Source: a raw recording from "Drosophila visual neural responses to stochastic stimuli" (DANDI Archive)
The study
The authors altered ion channel expression in single cell types of the fruit fly motion-detection circuit and asked how the timing of excitatory and inhibitory inputs to the direction-selective T4 and T5 cells relates to speed tuning. Mi4 is an inhibitory medulla input to T4.

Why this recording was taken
It is one of many recordings, here from a female control fly with no manipulation listed (Mi4_GC6f), for comparison with flies such as those with cacophony RNAi in Mi4. Mi4 neurons in the optic lobe of a living fly carry GCaMP6f (brighter when calcium rises), imaged by two-photon at 930 nm. One grey fluorescence panel. The session used visual stimuli, but what was shown during this clip, and when, is not stored. The clip runs 0 to 59.69 s in 195 frames, each averaging 4 raw frames (about 0.31 s), so faster changes are blurred; times assume 13 Hz, as the file's series header says 3 Hz, taken to be an error. It is an excerpt (raw frames 2493-3272 of 11369), apparently already motion-corrected, so black margins or jumps may be artefacts. Smoothed by 1 px, fixed contrast, no bleaching correction. Stripes or uniform flicker are probably stray stimulus light. Scale not recorded; the picture may be rotated or mirrored. No structures are labelled. The clip was not chosen for its content and may be uneventful.

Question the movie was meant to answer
Does the calcium signal of Mi4 neurons change over time in a control fly during a visual stimulus session, and if so where and how fast?

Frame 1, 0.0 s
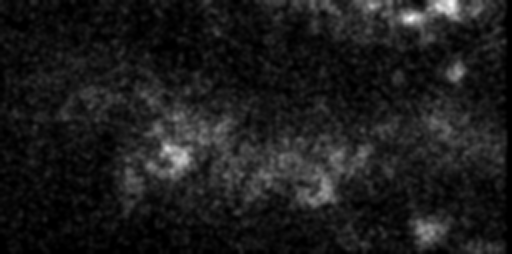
Mi4 neurons are columnar cells of the fly's medulla, roughly one for each point in visual space. From other work, each receives signals that began in the photoreceptors and passed through the lamina, depolarises when its patch of the visual field brightens, and releases GABA onto T4 dendrites in the deepest medulla layer, M10. Its response is relatively slow and sustained, and this inhibition reaches T4 on the side opposite to Mi9's input, helping T4 prefer one direction of motion. Voltage-gated calcium channels link depolarisation to transmitter release, so GCaMP6f gives an indirect, slower readout of Mi4 activity. This unmanipulated fly provides the baseline against which channel knockdown, such as cacophony RNAi, can be judged.

At the start, the Mi4 population has a weak, uneven signal: a faint band of neuropil crosses the field, with two stronger patches within it and brighter compact profiles near one edge. The band is probably a layer of neighbouring Mi4 arbors. The curved patch in the close-up, partly surrounding a dim centre, could be a columnar terminal, though a cell body with a sensor-poor nucleus is possible. Whether the bright sites hold more calcium or simply more indicator cannot be told until they change.

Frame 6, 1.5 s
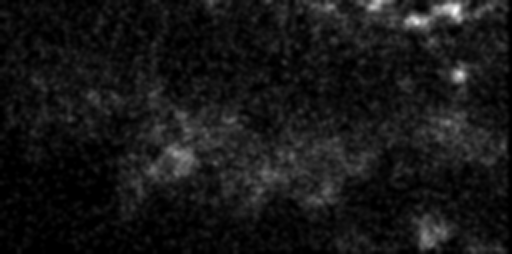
Calcium falls throughout the imaged Mi4 layer, so the clip probably opens at the end of a period of higher activity. The layer loses about a third of its signal between 0.3 and 1.5 s. The strongest patch and the fine processes beside it fall by roughly that much, the second patch by nearly half, and both the neuropil between them and the faint ends of the layer dim as well. A slight brightening at 0.3 s is no larger than the frame-to-frame noise, so it is not a secure calcium rise.

The edge profiles also dim, by about a fifth, while the compact round profile near them holds its brightness, which makes a general loss of light unlikely. The likely cause is that depolarising input to many columns ended or weakened, so that voltage-gated calcium channels closed, calcium was pumped out and GCaMP6f released it. A darkening of the visual field could do this, but the stimulus is unknown. Branches dimming with the patch favour an arbor over the cell body suggested earlier.

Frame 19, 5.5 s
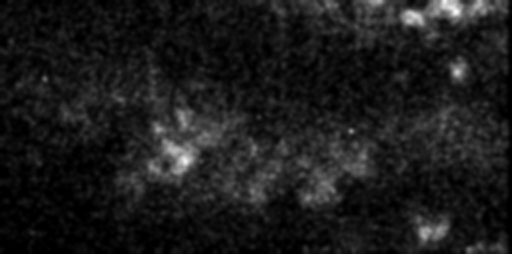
The Mi4 layer rests at low calcium for about three seconds and then begins a shared rise. From 1.5 to about 4.5 s the signal fluctuates around a low level in every part of the layer, and the small ups and downs of the strongest patch are mostly no larger than noise. From about 4.6 s the strongest patch, the second patch and its neighbour all climb, and by 5.5 s the layer is about a fifth brighter than during the low period. The faint far end has risen only slightly so far.

The edge profiles brighten by nearly a third within about half a second around 5.2 s. Thin parallel processes run between them and the layer, so they may be another level of Mi4 arbors receiving the same drive. Renewed depolarisation of many columns would let calcium enter faster than it is cleared, and GCaMP6f would smooth the sum. Light reaching many receptive fields, or a signal shared within the circuit, could start it; the trigger is unknown.

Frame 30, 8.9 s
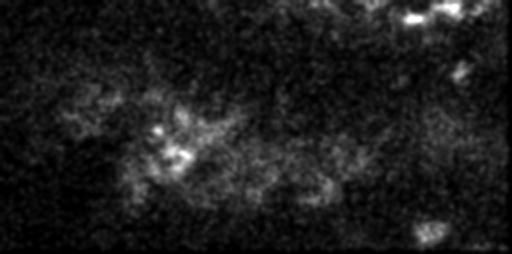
Calcium keeps rising across the Mi4 layer and stays high to the end of the interval. From 5.5 to 8.0 s the layer gains about a fifth and then levels off. The strongest patch and its processes climb to their highest level so far by 8.9 s, and the far end of the layer, faint until now, gains about half. The patch next to the second one rises early and begins to ease after about 8 s, whereas the second patch stays near one raised level. No travelling wave is evident.

A build-up over two to three seconds that then holds would fit sustained depolarisation of many columns. In other work Mi4 is a low-pass cell whose response to a lasting step does not decay (PMC7069908), so this is the time course expected if its input persists. The edge profiles are also brighter around 7.5–8.3 s, probably because calcium rises in those arbors too. Small movements of the tissue could alter outlines, such as the clearer ring around the dim centre, but would not raise the signal so far in all these places at once.

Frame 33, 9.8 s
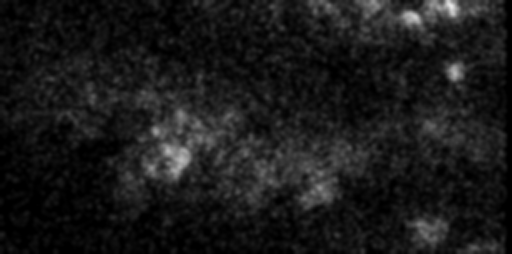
The raised calcium signal subsides across most of the Mi4 layer, faster than it built up. Within about 0.9 s the layer loses a fifth of its signal. The strongest patch falls by nearly a quarter, and its branches, the far end of the layer and the patch next to the second one fall by a quarter or more. The edge profiles dim too, while the second patch holds its level for now. The onset took two to three seconds, so this drop is clearly quicker.

The fall would fit the end of a shared depolarising input: calcium channels close, the arbors pump calcium out, and GCaMP6f unbinds. In vitro the indicator's calcium release is slow enough at room temperature to take a few tenths of a second or more (PMC5138832), so the true calcium fall may be faster still. The second patch may lag because its own input continued. A softer outline at 9.8 s suggests slight tissue movement as well, but this explains the coordinated loss poorly.

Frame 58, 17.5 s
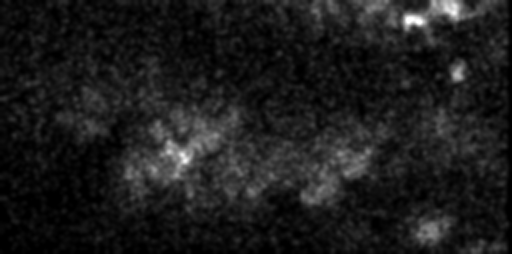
The Mi4 layer completes its fall, rests at low calcium for about four seconds and then enters a second shared rise. Signal is low from about 10.8 s and lowest around 13.5–14.8 s, when the second patch and its neighbour are at about two thirds of their average. The brightest patch also drops well below its 8.9 s level but remains the brightest part of the layer, which would fit a dense arbor or abundant indicator as well as residual calcium entry.

From about 15.1 s several columns brighten together with the edge profiles, which jump by about a third within half a second. The layer then climbs by 17.5 s to about 40% above its low, most strongly in the patch next to the second one. This rise starts about 10 s after the one that began near 5 s, and again the edge profiles lead and the brightest patch follows later. A repeated, shared input, possibly a regularly alternating stimulus, would explain the repetition better than independent activity in single columns, although two cycles cannot settle it.

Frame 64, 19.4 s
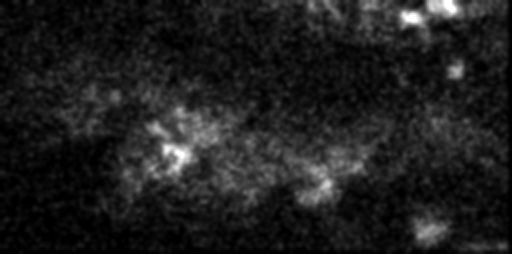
The second shared calcium rise reaches its peak across the Mi4 layer. After a brief dip near 18.2 s, the layer gains about a third to 19.4 s. The brightest patch and its branches climb, the neuropil between the patches rises with them, and the second patch gains most, reaching about 1.7 times its average. The far end of the layer brightens too, though less, and the edge profiles recover from their own dip.

The gain on top of an already raised level would fit continuing depolarisation, with extra calcium entry in the second patch, perhaps because its receptive field was driven more strongly. The dip is shared by the layer and the edge profiles and lasts only about two frames, so it may be a small tissue movement instead of a pause in activity. The small spot near the edge comes and goes meanwhile, and its flicker does not follow the layer. The compact profile beyond the second patch changes little, which argues against brighter illumination.

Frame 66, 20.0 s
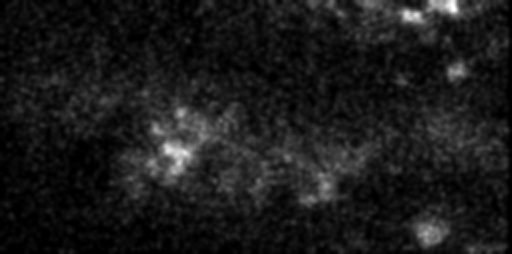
The shared calcium rise is ending throughout the Mi4 layer. Within 0.6 s the layer loses about a fifth of its signal. The second patch, its neighbour, the neuropil between the sites and the far end each lose between a quarter and a third, whereas the brightest patch falls by only about a tenth and its branches by rather more. The edge profiles dim by about a quarter, so both levels of the tissue switch off together.

If input to many columns dropped at once, calcium would be pumped out and GCaMP6f would unbind over several tenths of a second, matching this pace. As at 9.8 s, the signal goes down faster than it came up. The brightest patch may be slower because its input continued briefly or because its dense indicator holds signal longer. The compact profile beyond the second patch stays about as bright, which argues against a general loss of light.

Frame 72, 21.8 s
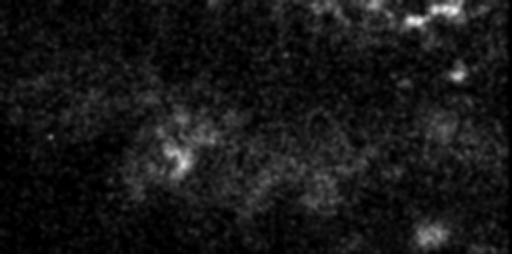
The Mi4 layer drops to its low level and then drifts slightly lower. Most of the fall is over by 20.3 s, about 0.9 s after the peak: the second patch is then only about half as bright as at 19.4 s, and the layer's ends and the edge profiles are back near their level before the rise. After that the second patch becomes diffuse and the brightest patch declines in small, noisy steps to 21.8 s, while the edge profiles stay low.

The fast part would fit the loss of shared input, with clearance and GCaMP6f unbinding setting the pace. A slow tail in the two strongest patches could mean weak remaining input or slow removal of calcium accumulated during the long raised period. It is only about a tenth of the signal and close to the noise, so it is tentative. The brightest patch remains visible throughout, which again fits a dense arbor or abundant indicator.

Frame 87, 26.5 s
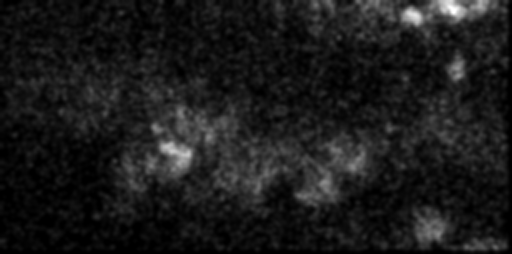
Calcium in the Mi4 layer stays low until about 24.6 s and then rises again in all parts of the layer. The low spans roughly 22 to 24.6 s; the especially dim moment at 24.0 s is one frame in which even dark background dims, and the flicker of the second patch before it is within noise. The edge profiles, the second patch and its neighbour lead, brightening clearly by 25.2 s, and the brightest patch with its branches follows to 26.5 s. By then the layer is a quarter to a third above its low.

This is the third such rise, after those near 5 and 15 s, so onsets come about 10 s apart. Independent spontaneous activity in single columns would be unlikely to keep such time, whereas a regularly alternating stimulus would. If light is the cause, a bright phase is the natural guess because Mi4 depolarises to brightening, but the stimulus was not stored. The edge profiles broaden as they brighten, which now looks like calcium rising in those arbors more than a shift of the plane.

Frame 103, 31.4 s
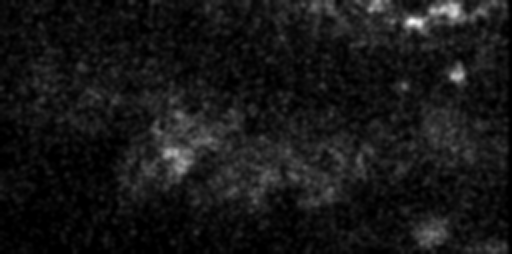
The third calcium rise builds to a sustained maximum over the whole Mi4 layer and then ends within about a second. From 26.5 to 28.0 s the far end gains about two fifths, and the brightest patch and its branches climb by about a quarter to their peak at 29.8 s. The patch next to the second one stays high all along, and the second patch fluctuates around a raised level. Between 29.8 and 30.2 s every part of the layer drops at once, most sharply in the second patch and its neighbour, and the edge profiles fall with them. By 31.4 s the layer is about a third below its peak.

The plateau of three to four seconds would fit a lasting depolarisation with little adaptation, as described for Mi4 as a low-pass cell (PMC7069908). The simultaneous drop points to the end of an input shared by many columns, about 10 s after the previous fall near 20 s. Columns still differ in size of response, and the brightest patch dims more slowly than its neighbours.

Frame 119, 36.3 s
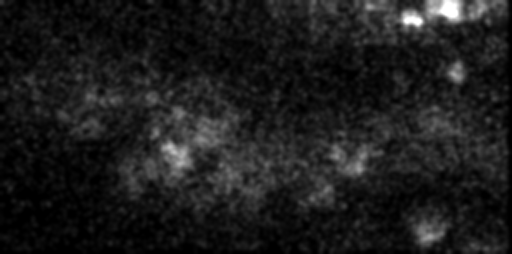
The Mi4 layer rests at low calcium and then begins a fourth shared rise. From 31.4 to 33.5 s every part of the layer is low, with the brightest patch standing out only modestly. A small increase from about 34 s holds until 36.0 s. The edge profiles then brighten by about half between 34.8 and 36.3 s, the patch next to the second one nearly doubles from its low, and the far end of the layer clears. The brightest patch gains only a little, and the second patch itself stays near its average.

Renewed depolarisation of many columns would explain the timing, about 10 s after the rise near 25 s, and the same order is seen again: edge profiles early, brightest patch late. That delay is a few tenths of a second to about a second; it could mean different levels or columns of the circuit rise at different rates. A slight shift of the plane may change outlines, but the regular return of this pattern makes calcium the better reading.

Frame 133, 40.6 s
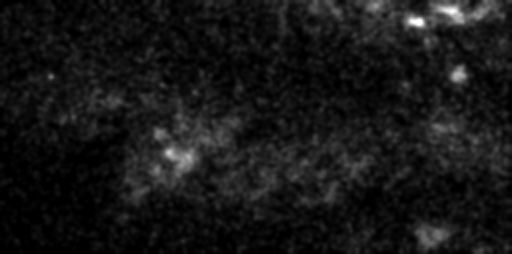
Calcium rises to a plateau across the Mi4 layer, holds for about three seconds and then falls abruptly. By 36.9–37.8 s the brightest patch, its branches, the far end, the second patch and its neighbour are all raised, and the edge profiles reach more than one and a half times their average. The second patch then eases, but the layer as a whole stays high until 39.7 s. By 40.6 s it has lost about two fifths of its signal, with the second patch and its neighbour falling hardest; the brightest patch still shows two bright points at 40.0 s before it dims.

Sustained input to many columns that switches off would fit this, since the fall takes only about 0.9 s and comes about 10 s after the fall near 30 s. GCaMP6f unbinding and calcium clearance could both contribute to that pace. The compact round profile near the edge keeps its brightness while the edge profiles dim, so a general loss of light or a simple change of plane explains the fall poorly.

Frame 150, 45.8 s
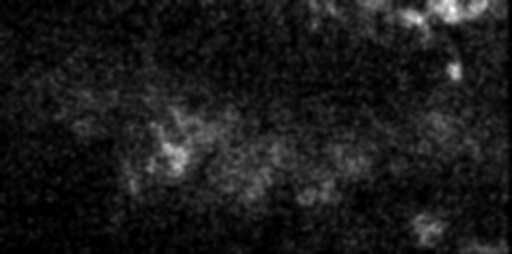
The Mi4 layer stays at low calcium for about four seconds and then starts a fifth shared rise. From 40.6 to 45.2 s the signal is low everywhere except for a brief brightening near 41.2 s. The brightest patch is dim at 42.5 s and weakest around 44.3–44.6 s, and the second patch is at little more than half its average. Between 45.2 and 45.8 s the layer gains about 30%: the brightest patch, its branches, the second patch and its neighbour, the neuropil between them and the far end all brighten, and so do the edge profiles.

Renewed input reaching many columns would raise calcium within this half second, and it arrives about 10 s after the previous rise near 35 s. The round profile near the edge changes shape, so the tissue may move slightly, but its brightness hardly changes, and the regular timing makes calcium the more likely cause. The low period shows how far the brightest patch can fall: its remaining signal probably reflects dense indicator plus resting calcium.

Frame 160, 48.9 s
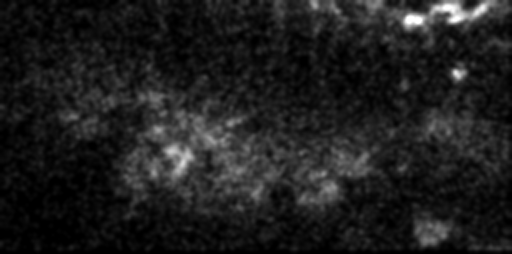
The fifth calcium rise builds across the Mi4 layer over about two seconds. After the quick step at 45.8 s the layer holds until 47.1 s and then gains about a quarter, to a high level from 47.7 s. The branches of the brightest patch, the neuropil between it and the second patch, and the far end are all clearer by 48.0 s, and the second patch and its neighbour continue to strengthen to 48.9 s. The brightest patch itself rises only modestly and mainly changes outline; at 47.7 s it surrounds a dim centre.

Gradual calcium entry during sustained input to many columns would fit this pace, and the edge profiles brighten in the same period. The step followed by a slower climb could mean that some columns or branches respond quickly while calcium accumulates in others, with GCaMP6f smoothing both. The edge profiles waver in sharpness, so small movements of the plane continue.

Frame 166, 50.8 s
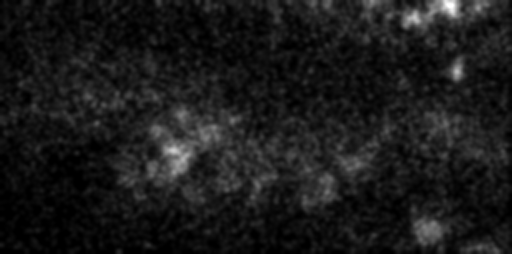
Calcium stays high in the Mi4 layer until about 50.2 s and then begins a rapid shared fall. The far end brightens to 49.5 s, the second patch peaks then too, and the brightest patch reaches its highest level of the interval at 50.2 s as a bright arc around a dim centre. By 50.8 s the layer has lost about a fifth of its signal. The brightest patch, its branches, both other patches and the far end all fall by roughly a fifth to a quarter, and the edge profiles dim by about a quarter with them.

This would fit an input to many columns switching off, with calcium cleared and GCaMP6f unbinding over several tenths of a second. It falls about 10 s after the drop near 40 s, continuing the rhythm. A slight dimming of the layer at 49.8 s does not last, so it was a fluctuation and not the start of the decline.

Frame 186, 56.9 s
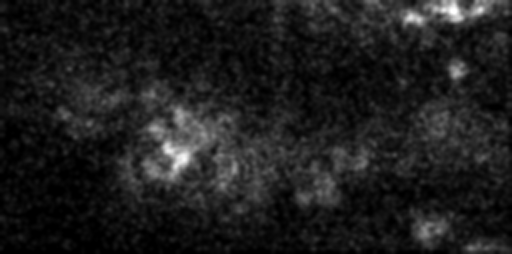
The Mi4 layer completes its fall, rests at low calcium and then begins a sixth shared rise, strongest around the brightest patch. By 51.4 s the whole layer is back at a low level, where it stays until about 54.5 s. The second patch brightens briefly near 55 s. Between 55.7 and 56.9 s the layer gains about a third: the brightest patch and its branches rise by about half or more, the neuropil beside them and the far end by about a quarter to a half, and the second patch and its neighbour only slightly. The edge profiles brighten by about a fifth.

Depolarisation that outpaces calcium clearance over about a second would fit this, again about 10 s after the previous rise near 45.5 s. The larger gain around the brightest patch could mean that those columns were driven harder this time, or that the others are slower. The swing shows that abundant indicator alone cannot explain this patch's brightness, even though its low level stays above the rest of the layer.

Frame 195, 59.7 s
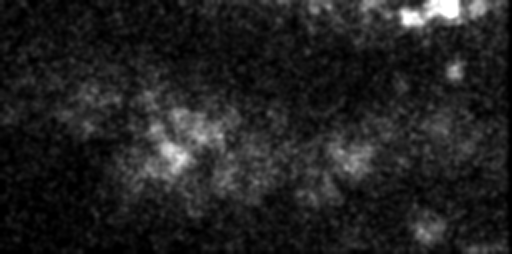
The sixth calcium rise continues to the end of the clip. The layer as a whole stays at a high level from 57 s and ends as bright as it has been. The brightest patch dips by about a tenth between 58.2 and 59.1 s, little more than the noise, and then recovers, while its branches hold their level. Meanwhile the far end and the patch next to the second one keep gaining, the latter to about 1.7 times its average at 59.7 s, and the edge profiles brighten steadily. Only the second patch weakens.

Calcium entry that still exceeds clearance in most columns would fit this; the differing patches suggest local input on top of the shared drive.

Over the minute, the Mi4 arbors in view rose and fell together about every 10 s: high for roughly four to five seconds, low for the rest, with a slow rise and a quicker fall. The regular timing strongly suggests a repeating stimulus, though its nature is unknown. Faint background that barely changes rules out stray light as the main cause, and the movements are too small to produce the swing.

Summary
Mi4 neurons are columnar medulla cells. From other work, they depolarise when their patch of the visual field brightens, respond as low-pass cells whose signal outlasts a step without decay, and release GABA onto T4 dendrites, helping T4 prefer one direction of motion (PMC7069908, PMC5435463). Here, GCaMP6f reports their calcium indirectly and with some delay.

Almost all the Mi4 arbors in view rose and fell together about every 10 s. The clip opens at the end of one raised period. Calcium then begins to rise near 5, 15, 25, 35, 45.5 and 55.5 s, stays high for roughly four to five seconds, and falls near 0.5–1.5, 9.5, 20, 30, 40 and 50.5 s; the last rise is still under way at 59.7 s. The edge profiles, probably another level of Mi4 arbors, follow the same rhythm. The brightest patch is raised by about 35% in the high periods and the far end of the layer and the patch next to the second one by about 60–75%, so the brightest patch is not the most strongly modulated: part of its brightness is probably dense arbor or abundant indicator.

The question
Yes: the Mi4 calcium signal changes over time, throughout the imaged layer, with a period of about 10 s (if the imaging rate is 13 Hz). Rises mostly take about two to three seconds and falls about one to one and a half, with frame averaging and GCaMP6f limiting the fastest estimates. Stray light and focus do not explain it: dark background rises only about 4% and a compact round profile about 7%, and the tissue moves too little to produce such changes. Other recordings of the same kind from different control flies also show a rhythm of about 10 s, which points to the stimulus schedule as the pacemaker. A slowly alternating light or pattern is the likely cause, with a bright phase the natural guess, but without stimulus timing this remains an inference. One control clip cannot show an effect of channel knockdown.

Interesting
1. Columns share the rhythm but differ in detail. The second patch peaked strongly at 19.4 s, the area around the brightest patch led at 56–57 s, and the second patch weakened while its neighbour gained at the end. Separate receptive fields or local input on top of a shared drive could explain this. Confidence is high for the shared rhythm, low to moderate for the local differences. Mapping each column's receptive field, then comparing darkness with full-field and local stimuli, would test it.

2. The signal climbs slowly and holds, but drops faster. Calcium may build up during lasting depolarisation and be cleared promptly when input ends, as a low-pass, sustained cell would do. Confidence is moderate. Light steps of several lengths, with voltage imaging alongside calcium, would separate membrane potential, calcium handling and indicator kinetics.

3. The edge profiles and the patch next to the second one tend to rise a few tenths of a second before the brightest patch, whereas the falls are nearly simultaneous. Different arbor levels or columns may rise at different rates. Confidence is low to moderate, since the lead is only one or two frames. Faster volumetric imaging with a calcium-independent label would test this and correct for movement.

